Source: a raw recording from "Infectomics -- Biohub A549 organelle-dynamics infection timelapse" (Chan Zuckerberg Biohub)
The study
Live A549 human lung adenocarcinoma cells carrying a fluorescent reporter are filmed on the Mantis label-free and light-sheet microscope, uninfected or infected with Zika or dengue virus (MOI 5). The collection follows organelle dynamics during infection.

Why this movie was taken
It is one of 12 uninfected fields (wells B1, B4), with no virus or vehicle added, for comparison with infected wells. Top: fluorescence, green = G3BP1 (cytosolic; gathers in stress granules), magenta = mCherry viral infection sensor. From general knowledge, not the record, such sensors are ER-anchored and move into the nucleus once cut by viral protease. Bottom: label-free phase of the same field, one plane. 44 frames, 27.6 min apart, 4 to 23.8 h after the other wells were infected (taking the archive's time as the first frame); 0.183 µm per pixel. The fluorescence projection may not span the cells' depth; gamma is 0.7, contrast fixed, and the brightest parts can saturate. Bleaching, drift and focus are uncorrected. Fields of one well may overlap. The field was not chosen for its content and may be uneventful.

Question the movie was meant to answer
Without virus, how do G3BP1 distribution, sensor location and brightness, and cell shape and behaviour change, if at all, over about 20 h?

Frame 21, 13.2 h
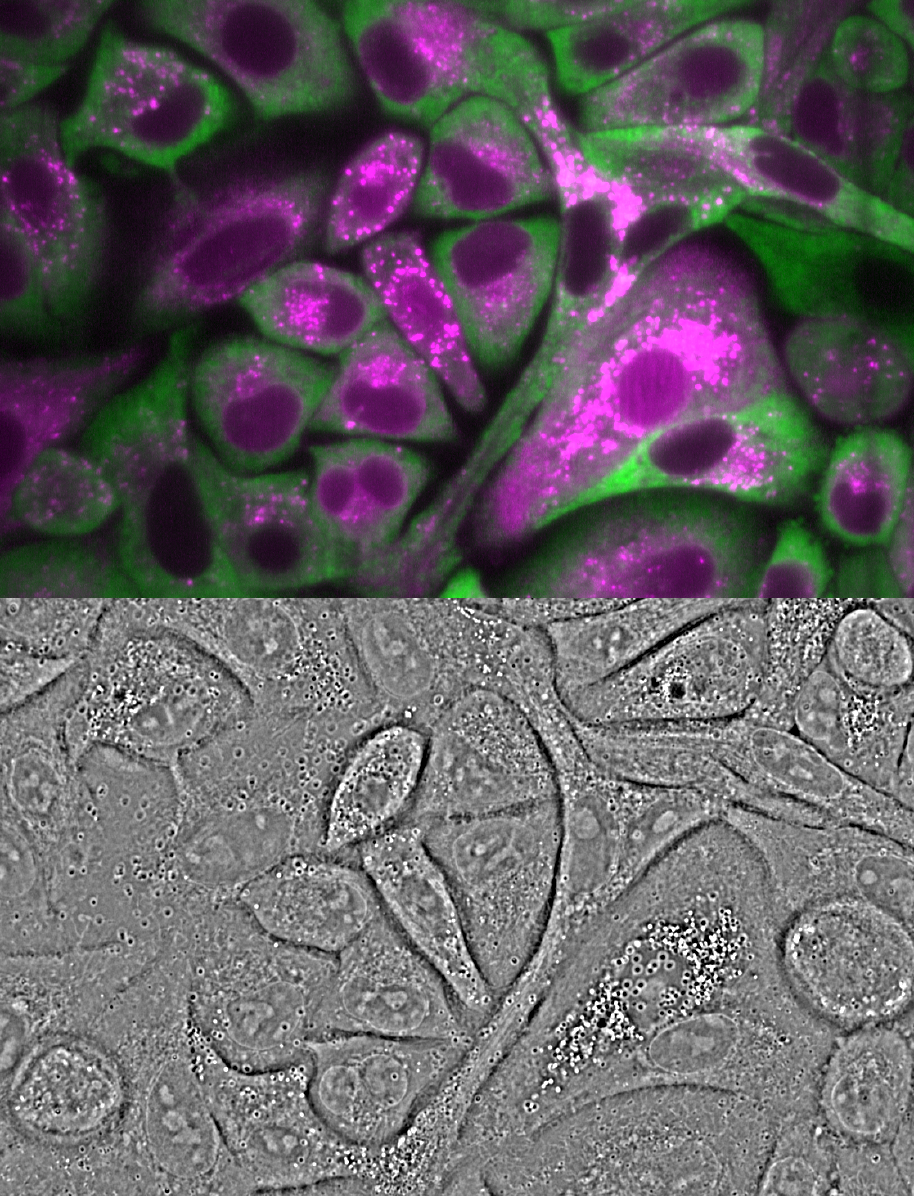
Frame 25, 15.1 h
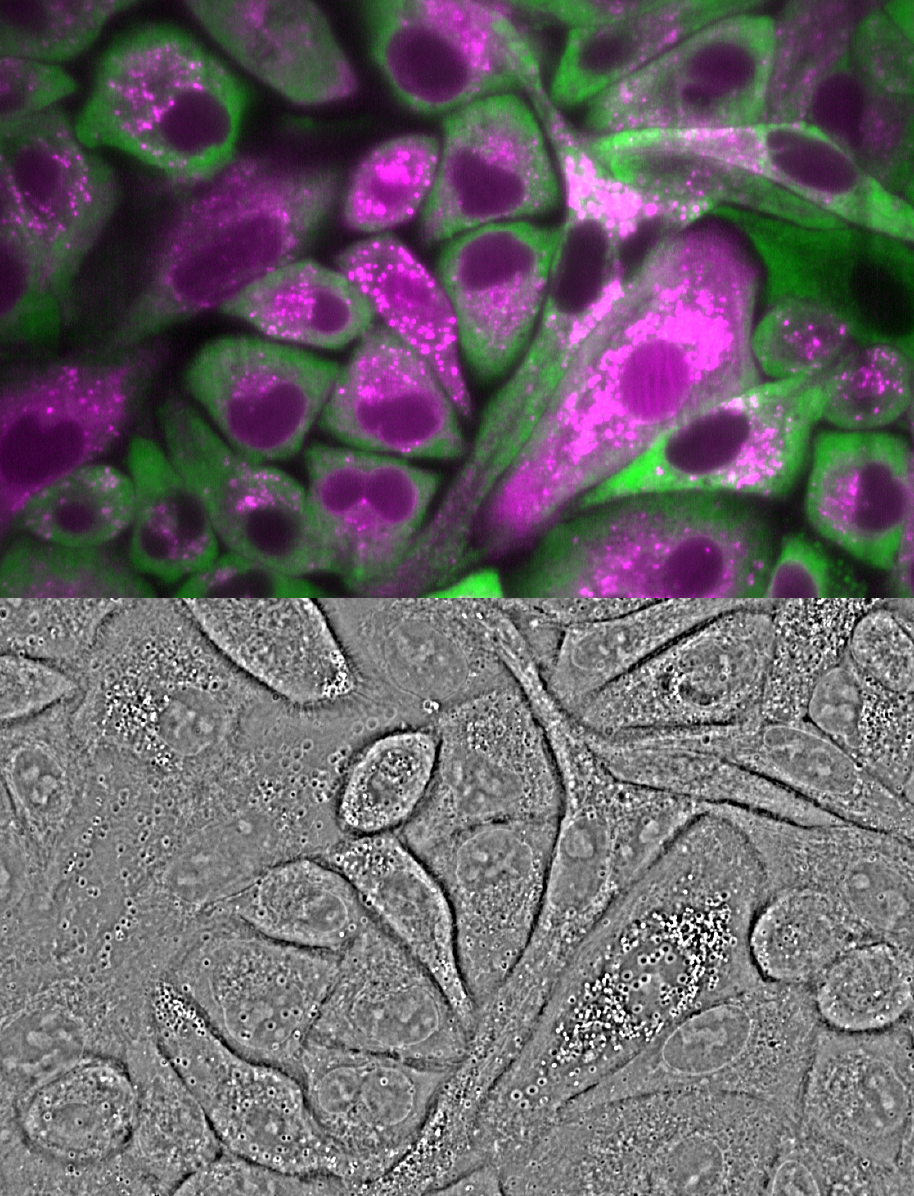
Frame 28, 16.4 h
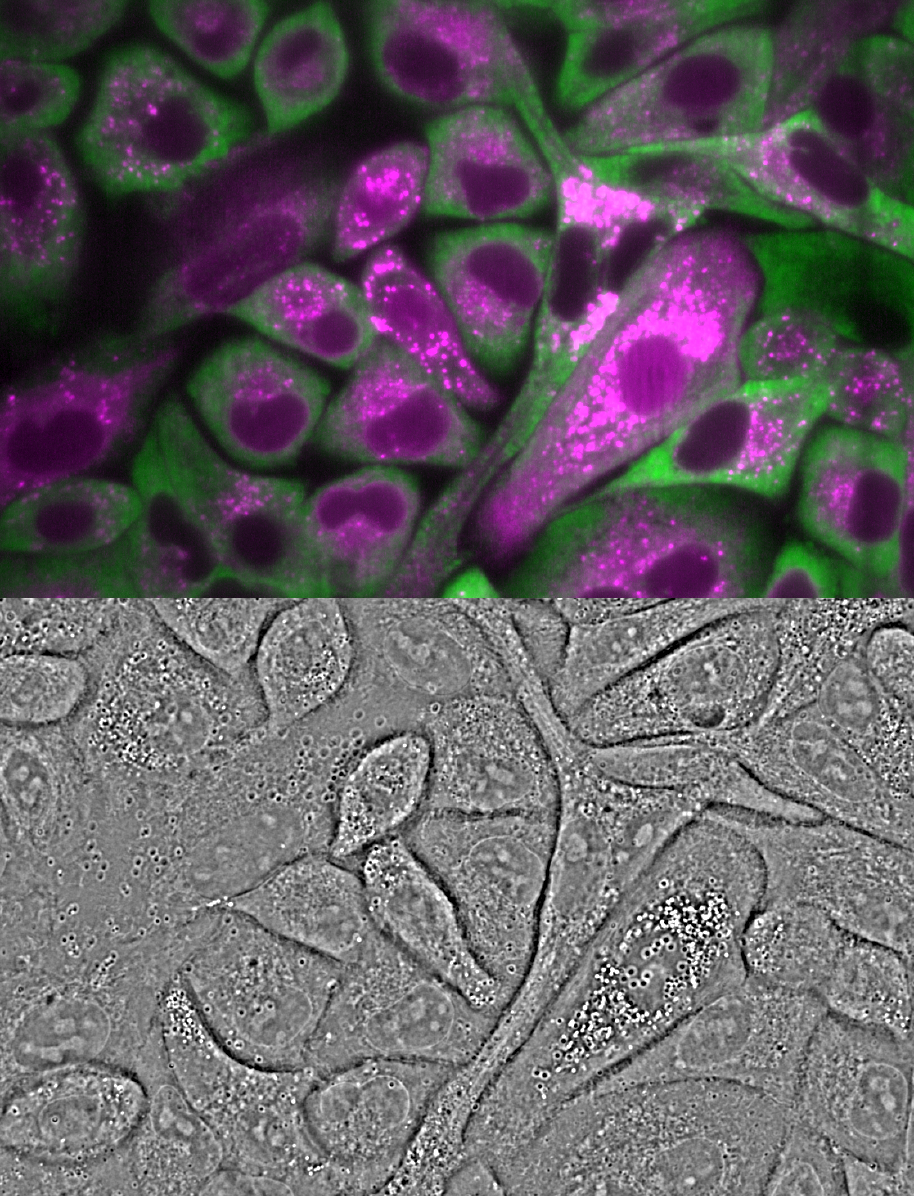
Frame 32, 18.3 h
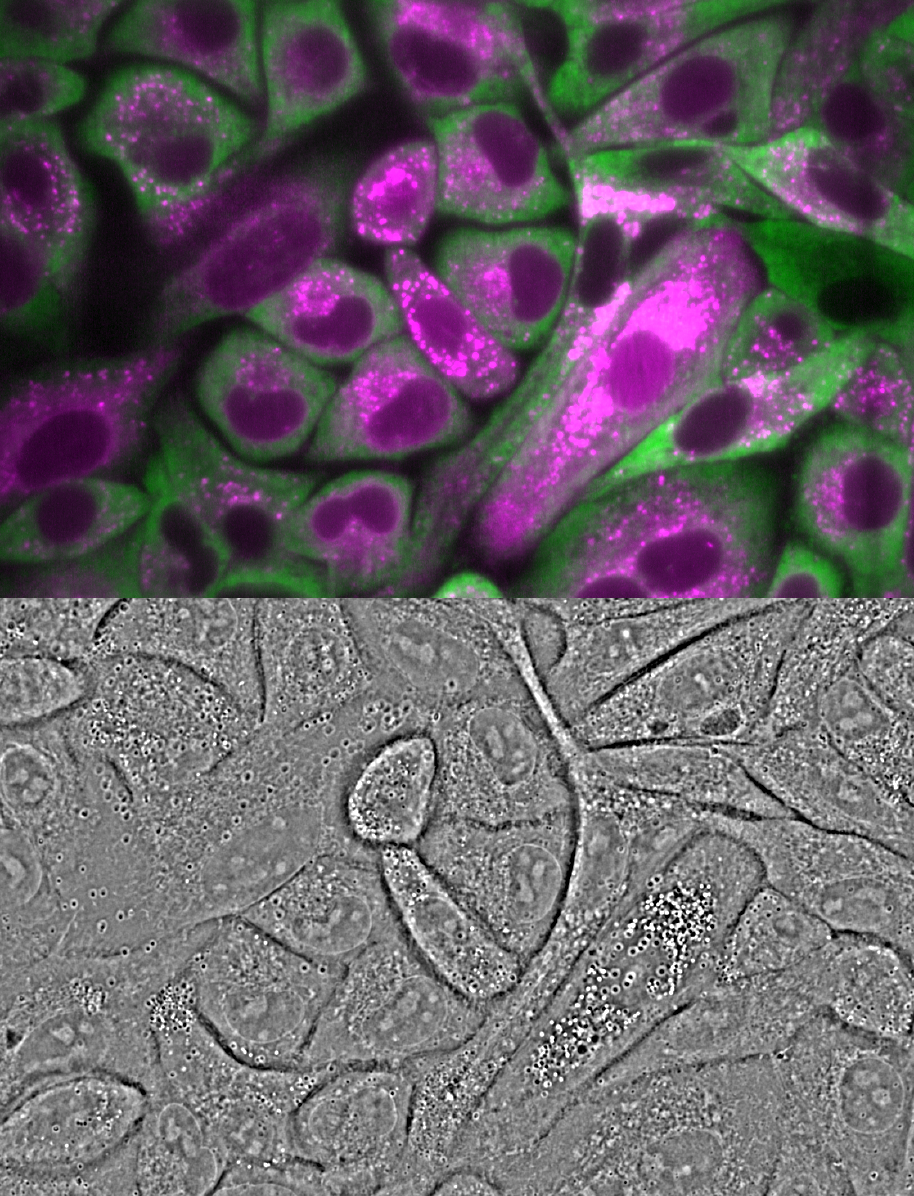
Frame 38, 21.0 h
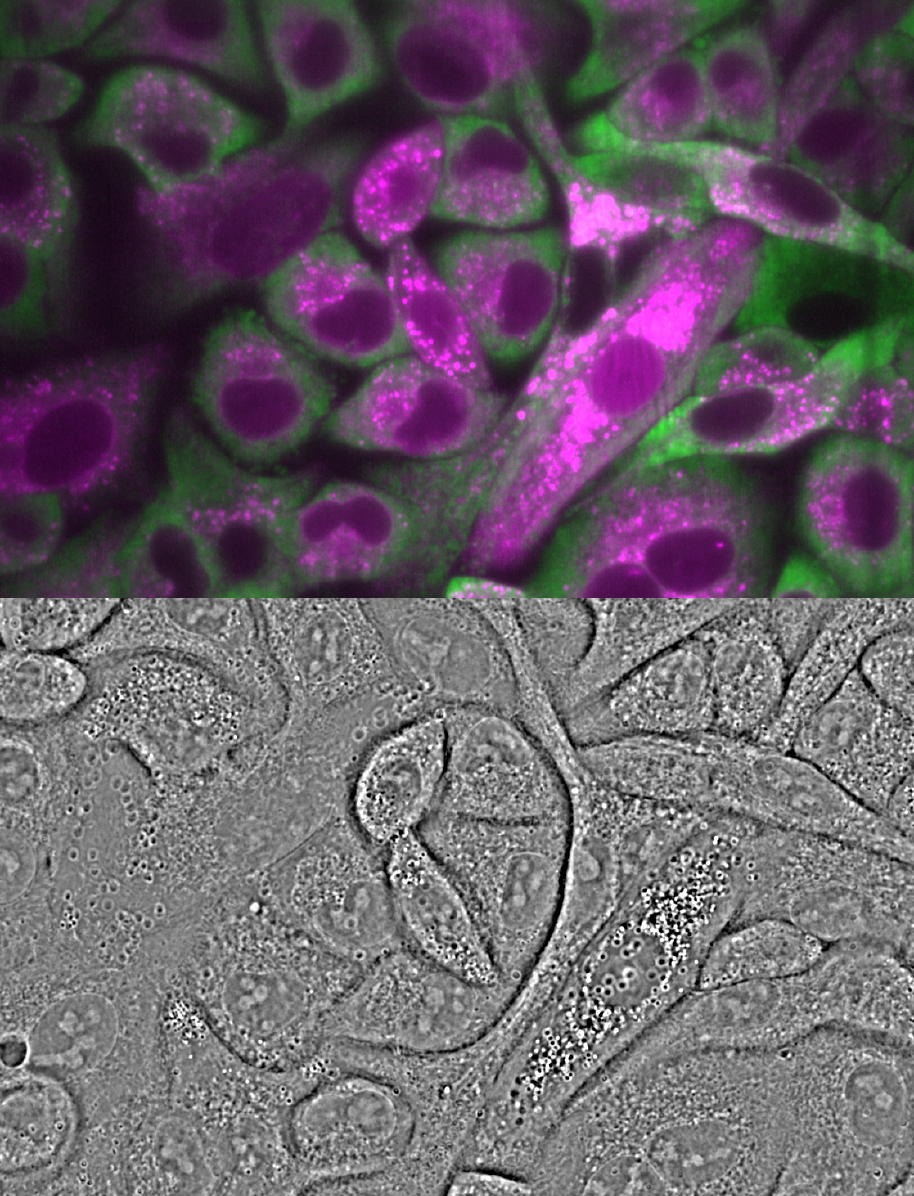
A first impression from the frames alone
The nucleus-puncta axis turns in both sisters hours after mitosis while the cell outlines barely change. In the upper sister the puncta lie up and to one side of the nucleus at 15.5 h, above it at 16.4 h, to its left at 16.9-17.8 h and below it, facing the sister, from about 19.2 h. In the lower sister they lie below the nucleus to 15.5 h and to its left from 16.9 h. The two turns run in opposite senses, and the indented or flattened side of the nucleus keeps facing the puncta. The notes treat the indentation as a fixed product of mitotic exit; this suggests nucleus and pericentrosomal organelles turn together as a unit. If the puncta mark the centrosome, the cells are resetting internal polarity inside a nearly fixed, crowded footprint, perhaps through dynein or in response to new junctions. The link to the centrosome is a guess.

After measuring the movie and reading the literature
Sister cells' nuclei turn inside nearly still cells
In one pair of daughter cells, hours after division, one nucleus turned about half a circle and the other about a quarter circle the opposite way, and the small bright spots beside each nucleus changed sides with it while the border between the two cells hardly turned.

What cannot be tested comes first: no channel marks the centrosome, the puncta are unidentified, frames are 27.6 min apart, and nothing was inhibited. The cause and any polarity programme are therefore untested. What follows concerns one sister pair.

The turn is real in 2 of 2 sisters. After the plate at 10.9 h the daughters settle on either side of a nearly horizontal border. Between 15.5 and 19.2 h the upper nucleus-to-puncta axis swings about 204° counter-clockwise; between 15.5 and 18.3 h the lower swings about 96° clockwise. The axis alone would be weak evidence: when a nucleus moves aside, its organelles must lie opposite, and the direction from nucleus to cell centre turns as far. The decisive test is whether nucleoli turn. Registration of the phase image inside each nucleus gives +195° and -95°. One upper step is ambiguous by 30°, and the automatic tracker found a smaller upper total, 155°. The border and field stay nearly still, although outlines change.

Could the processing have made it? The fluorescence projection could hide depth, and phase is one plane, so a roll could change the nucleoli seen. But two differently acquired channels agree over the whole turn, all 44 frames were used rather than the excerpt, and no averaging over time was applied. A contribution from tilt is not excluded.

The stronger reading, a unit resetting polarity after mitosis, is less secure. In the upper cell the axis moves 100° while the nucleus moves 45° (frames 27-30); in the lower the nucleus once tilts 45° with the axis still. Of four reliably turning nuclei, the axis followed comparably in three; in a top-left cell not seen to divide, the nucleus turned 190° and the axis about 52°. Of four measured daughters, three turned 75° or more and one did not. The sisters' steps are not synchronous and their final axes are not mirror images.

Elsewhere, none of 65 nuclei in four other movies turned 150°; 6 of 65 reached 75°. Tracks were selected for clean segmentation and fields may overlap.

The record is silent and has no paper. The nearest paper opened shows Caco-2 nuclei rotating about 50° per hour with their cytoplasm, always clockwise, and again in two-cell colonies after division. Left as new is a limited, opposite-sense turn in one crowded A549 sister pair: a new case of a known behaviour.

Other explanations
1. Puncta drift around a fixed nucleus: for this pair, against it are nucleolar turns of 195° and 95°; <3%.
2. Whole-cell rotation, stage drift or frame jump: against it, stable border and field; <3%.
3. Axis turn only from an off-centre nucleus translating: accounts for much of the axis signal (geometric axis +214°, -127°) but not the nucleolar rotation; it is part of the best explanation.
4. Programmed post-mitotic polarity reset led by the centrosome: for it, the lower axis leads the nucleus by one frame (lag correlation 0.66 against 0.02); against it, the upper shows no lead (0.22 against 0.32), a cell not seen to divide also turns, 1 of 4 measured daughters does not turn, final axes are not mirror images, steps are not synchronous; no marker. About 8%.
5. Intrinsic cell chirality: opposite senses in the two sisters argue against; about 5%.
6. Registration aliasing or 3D tilt: phase is a single plane, so a roll or focus change can alter the nucleoli seen. The search covered the full circle and most large steps score 0.77-0.87 against about 0.5 for competing angles, but the 45° step is weak. It is a real problem for the upper 9.5 h daughter: automatic total 200° from steps of 80-95° at the search limit, while its axis moved about -40°; not counted.

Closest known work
PMC12387757 (opened by keyword passages), the nearest: isolated Caco-2 cells rotate their nuclei about 50°/h with circulating cytoplasm, measured by nuclear texture, driven by actomyosin; rotation resumes in two-cell colonies after division. Same: carcinoma epithelial cells, texture-measured rotation with cytoplasm following, similar speed (here about 53°/h upper, 35°/h lower). Different: always clockwise, persistent, isolated cells. Left as new: a limited turn in opposite senses in one sister pair, in crowded A549 cells.
PMC6237597 (opened by keyword passages): nuclear rotation in confluent Caco-2, attributed to actomyosin; no sister pairs or organelle axis in the passages seen.
PMC7290758 (abstract only): compact Golgi around the centrosome in G1; no rotation in the abstract.
PMC2893098 (abstract only): centriole movement to the intercellular bridge and back around cytokinesis; earlier than this event.
PMC8933627 (abstract only): centrosome movement towards the cytokinetic bridge before abscission.

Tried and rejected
Automatic whole-cell segmentation failed (leaks or collapse to the nucleus), and one run ended without output; hand-drawn polygons replaced it. Sister synchrony: none (r = 0.05). A consistent puncta lead: lower cell only. The '200°' turn of the upper 9.5 h daughter was discarded. General one-unit coupling: contradicted by the top-left cell. Small green spots among the puncta might suggest a centrosomal site, but bleed-through was not tested, so they were not used.

